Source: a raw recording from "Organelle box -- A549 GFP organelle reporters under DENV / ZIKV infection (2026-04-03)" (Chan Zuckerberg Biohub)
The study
Live A549 human lung adenocarcinoma cells, each well carrying one GFP-tagged organelle marker, were imaged in 3D on a spinning-disk confocal in two uninfected wells, a Dengue-virus well and a Zika-virus well. The collection allows organelle markers and cell appearance to be compared across these conditions over time.

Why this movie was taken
It is one field of an uninfected control well (A3), one of 17 control fields for this marker; it was not chosen for what it shows. Left: GFP-tagged PNPLA2, a marker for lipid droplets, as a maximum projection that may not span the full cell depth; reduced in size, gamma 0.7, fixed contrast, brightest parts can saturate. Right: label-free phase of the same field, one plane, reconstructed from brightfield. Scale 0.352 µm per pixel. There are only 4 frames, at 0, 6, 12 and 18 h after the first; filming began a few hours after virus was added to the infected wells. Cells can move, divide or detach unseen between frames. No correction for bleaching, drift or focus was added. No nuclear, membrane or infection channel is shown.

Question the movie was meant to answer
Without virus, what do the PNPLA2-GFP signal and the cells look like over 18 h, and does either change?

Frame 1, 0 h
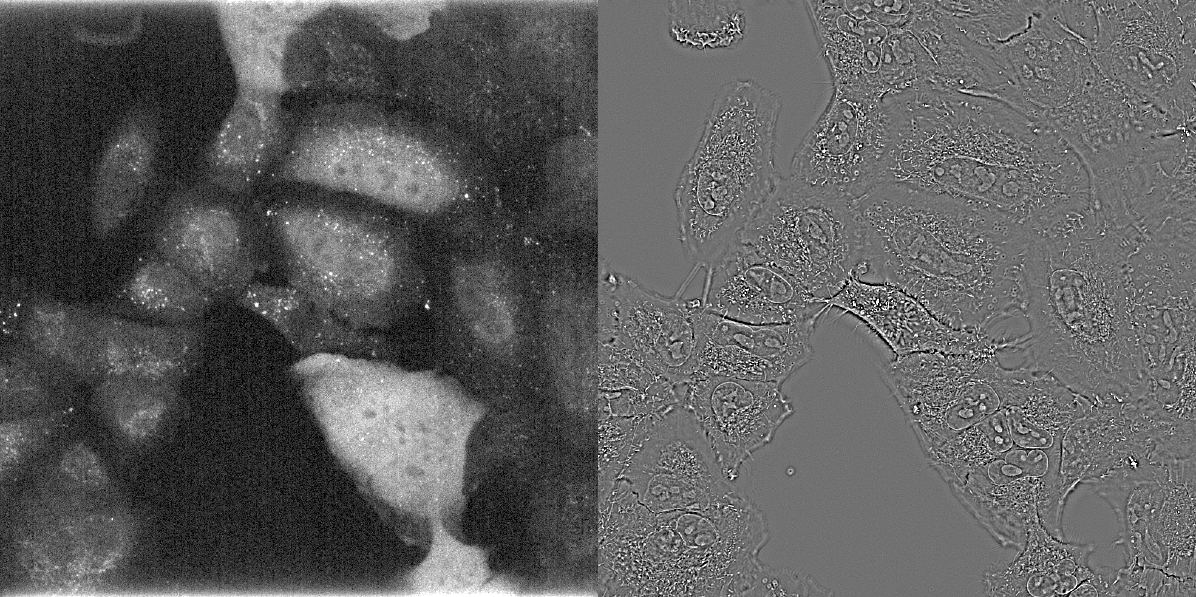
These are A549 lung adenocarcinoma cells growing as an incomplete epithelial sheet, and at least one is dividing. PNPLA2, also called ATGL, is the lipase that starts triglyceride breakdown: on the lipid-droplet surface it frees a fatty acid for oxidation, membrane synthesis or signalling. In other systems, ABHD5 activates it and G0S2 inhibits it [PMC3198459]. Dengue and Zika viruses alter droplet stores, up or down depending on cell type [PMC11051834], so this uninfected well asks how much the enzyme's distribution and the cells vary without virus.

Most cells are spread, with intact nuclei and nucleoli, and about a fifth of the field is open space. The narrow cell bridging the top of the gap differs: it has pulled in on fine retraction fibres, and its nucleus and nucleoli are replaced by a rosette of short rods, which fits condensed chromosomes in prometaphase. It keeps bright PNPLA2 puncta at one end.

PNPLA2-GFP divides between small puncta, probably droplets carrying the enzyme, and a diffuse pool. The puncta stand out in dim and intermediate cells, and expression differs greatly between cells. The brightest region, beside the gap, is almost evenly filled, nuclei included, with dark spots that fit excluded nucleoli; phase shows several clustered nuclei there, so it may be one multinucleate cell or closely packed sisters. Its diffuse signal probably reflects high expression saturating droplet sites or some freed GFP, and could mask puncta. The puncta report where the enzyme sits, not its lipolytic activity.

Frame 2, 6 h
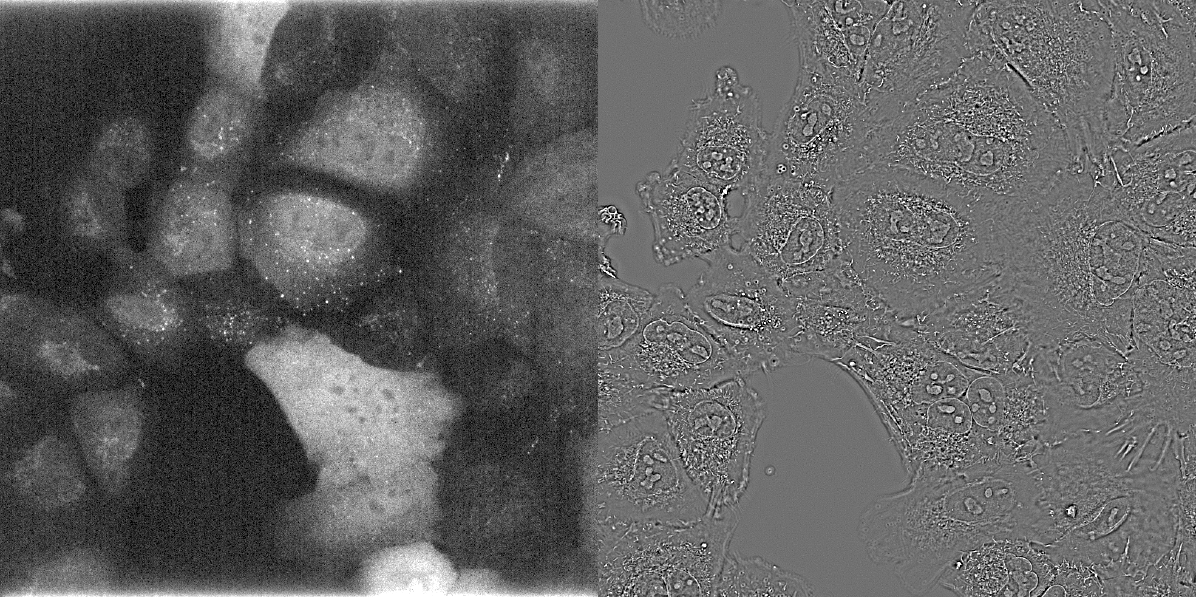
Without virus, the sheet is both migrating and proliferating, and open space falls from about 20% to 14% of the field. The high-expressing cells push into the gap: their leading corner advances roughly 11 µm beyond a field drift of about 7 µm, and a broad, thin lamella spreads below, most likely driven by actin protrusion at the free edge. One nucleus now lies in that separate, dimmer spread cell, while three remain clustered above. This favours packed cells over a single multinucleate cell for at least part of the earlier group, though its exact origin went unseen.

The contracted bridging cell, which looked prometaphase at 0 h, is gone. Two flat, dim cells with fine PNPLA2 puncta now lie along the same edge, above the bright group. They are probably its daughters, respread and still carrying droplets, although the division itself fell between frames.

The isolated cell across from the sheet has likewise been replaced by two smaller, similarly dim neighbours, which suits a second division, although an incoming cell cannot be excluded.

The large elongated cell above now looks more diffuse, with about half as many bright puncta as before, while the cell below it has at least as many. Droplet turnover, enzyme release or a focus difference could explain this; there is no shift shared by all cells.

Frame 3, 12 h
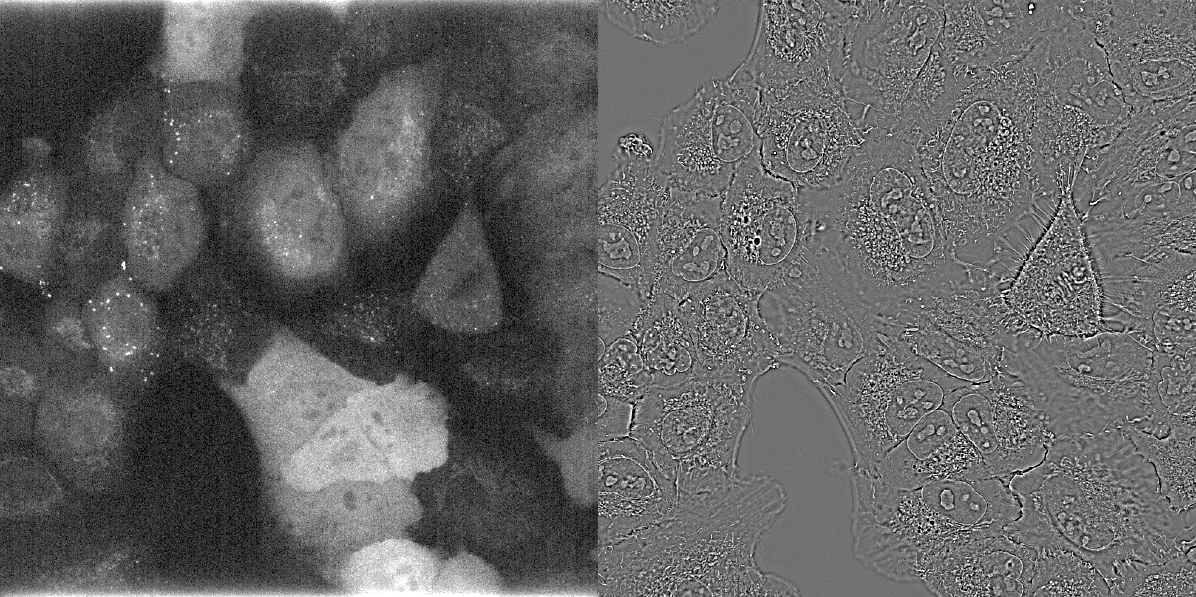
The sheet keeps closing its free space, now about 8% of the field, and cells are still dividing. Its upper part has shifted into the open area, where the two small neighbours seen earlier now appear to be built into a continuous layer, while a broad lamella from below narrows the remaining gap. The high-expressing group now resolves into differently bright, bordered cells. Two nuclei share the brightest territory, but a thin dark seam runs between them, strengthening the packed-cell reading.

A triangular cell deeper in the sheet has contracted and trails thin retraction fibres. It is very probably in metaphase: a band of condensed rods about 17 µm long crosses its middle where a nucleus should be, and diffuse PNPLA2-GFP drops by about a third along that band, as expected if chromosomes exclude it. Like the earlier bridging cell, it has not rounded fully.

PNPLA2 distribution changes cell by cell. Near the gap, one cell, probably the one with a crescent of puncta at 6 h, now has brighter puncta ringing its nucleus; droplet growth, clustering or more enzyme per droplet could explain this. The two large moderate expressers, by contrast, both show fewer distinct puncta than at 6 h. A neighbour near the gap has accumulated refractile granules. They coincide with dark spots in its PNPLA2 signal, so they may be vacuoles, or droplets with little enzyme, rather than the enzyme's puncta.

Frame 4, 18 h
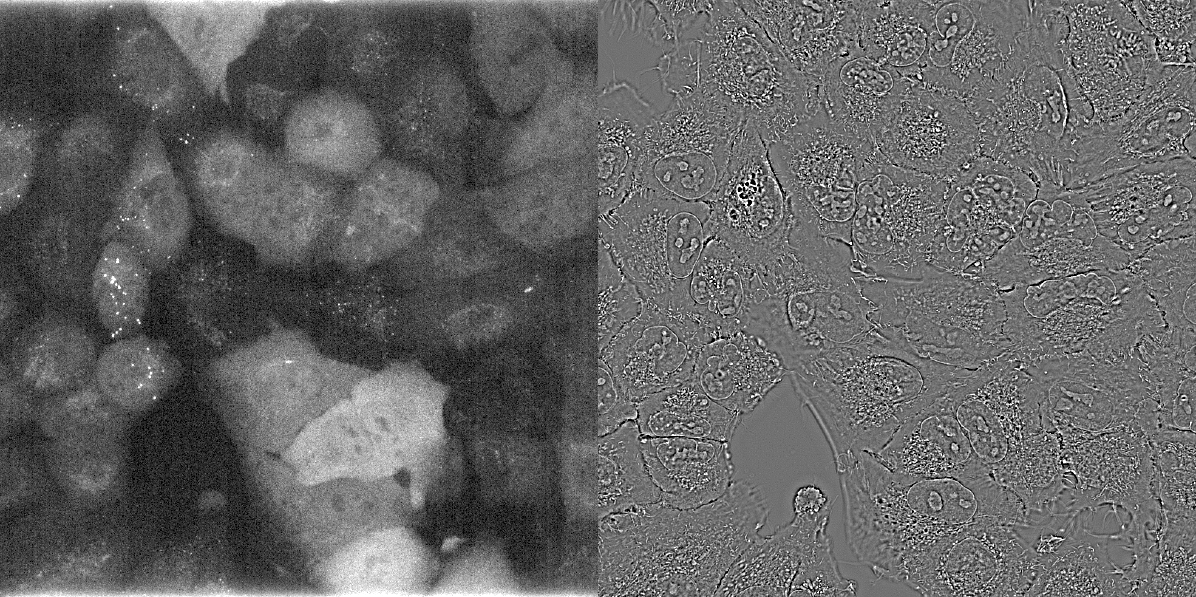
The uninfected sheet is now nearly confluent: cells have filled most of the free space at the upper edge, the lower gap has narrowed, and only about 2% of the field stays open. A small rounded, blebbed body about 10 µm across, with little PNPLA2 signal, sits on the tip of a protrusion from the cell below the gap. It may be a retracting, blebbing cell front or a fragment stuck to it.

The triangular metaphase cell is gone. Two dim neighbouring cells with lobed nuclei lie close to its place and could be its daughters, though they cannot be traced. Beside the gap, two neighbours now carry bright PNPLA2 puncta where one stood out before, which suits droplets shared between daughters, or migration. Where two large moderate expressers stood, a cluster now holds about four separate organelle masses, some beside lobed nuclei. Division or rearrangement could give this. The cluster is more diffuse, with sparser puncta.

The cell with refractile granules now has more of them, again over dark spots in its GFP signal. In the brightest territory the seam between the two nuclei is no longer clear, but organelles lie on opposite sides of the pair. Adjacent cells remain the better reading, with a binucleate cell not excluded.

Over 18 h, distinct PNPLA2 puncta in this field fall by roughly 40%, mostly through loss in the large moderate expressers, while some smaller cells keep or gain bright ones. This is therefore not a change common to all cells, and poorer contrast above diffuse signal or thicker cells may contribute.

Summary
PNPLA2 (ATGL) frees fatty acids from triglyceride at the droplet surface, and its tagged form is divided here between puncta, probably droplets, and a diffuse pool that appears to enter the nucleus. The A549 cells meanwhile divide and spread, taking an incomplete epithelium close to confluence.

At 0 h the sheet has open edges, puncta stand out mainly in dim and intermediate cells, the brightest region looks almost evenly filled, and the cell bridging the gap appears to be in prometaphase. By 6 h two flat punctate cells, probably its daughters, lie in its place, the bright group has advanced behind a lamella, and two small cells replace one isolated cell. By 12 h the upper layer is nearly continuous, the bright group shows internal borders, and a contracted triangular cell carries a metaphase-like plate that excludes diffuse GFP. One cell near the gap has bright puncta around its nucleus. By 18 h two neighbours there carry such puncta, the large moderate expressers have given way to a more diffuse cluster, and a blebbed body sits on a protrusion into the small remaining gap.

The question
Partly answered. Without virus, PNPLA2-GFP remains a mixture of puncta and diffuse signal that differs strongly between cells in all four frames. Distinct puncta fall by roughly 40% in this field, mostly in the large moderate expressers, while bright puncta become prominent beside the gap. Two other uninfected fields checked differ from each other: one falls similarly and one ends slightly above its start, so the fall is not a constant feature of controls. Mean GFP over the field rises by about a fifth, at least partly because cells fill empty space. The cells clearly change arrangement: open space drops from about 20% to 2%, as in the other two control fields, which also close most of theirs. Six-hour gaps leave identities and division outcomes uncertain, and bleaching, focus, thickness and diffuse signal could alter puncta visibility. Three fields cannot define the control range or show lipolytic activity.

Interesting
1. Refractile granules accumulate in one cell at 12 and 18 h, overlapping dark spots in its GFP signal at both times. They could be vacuoles, or droplets carrying little PNPLA2. The accumulation and overlap are fairly clear, the identity uncertain. A neutral-lipid dye with LAMP1 and PLIN2 labelling would separate these.

2. The high-expressing group looks nearly uniform at 0 h but has sharply bordered brightness steps at 12 and 18 h. Related cells may have diverged in expression or thickness, or different cells may overlap; confidence is low. A seam at 12 h favours two adjacent cells in the brightest territory. Frequent 3D imaging with membrane and nuclear markers, normalised to a volume marker, would test this.

3. Conspicuous puncta favour dim or intermediate cells. Tagged enzyme may exceed droplet sites in bright cells, or diffuse signal may hide puncta; the pattern is moderately clear, the cause unknown. Oleate loading with a droplet dye, an expression titration and a blot for free GFP could distinguish these.

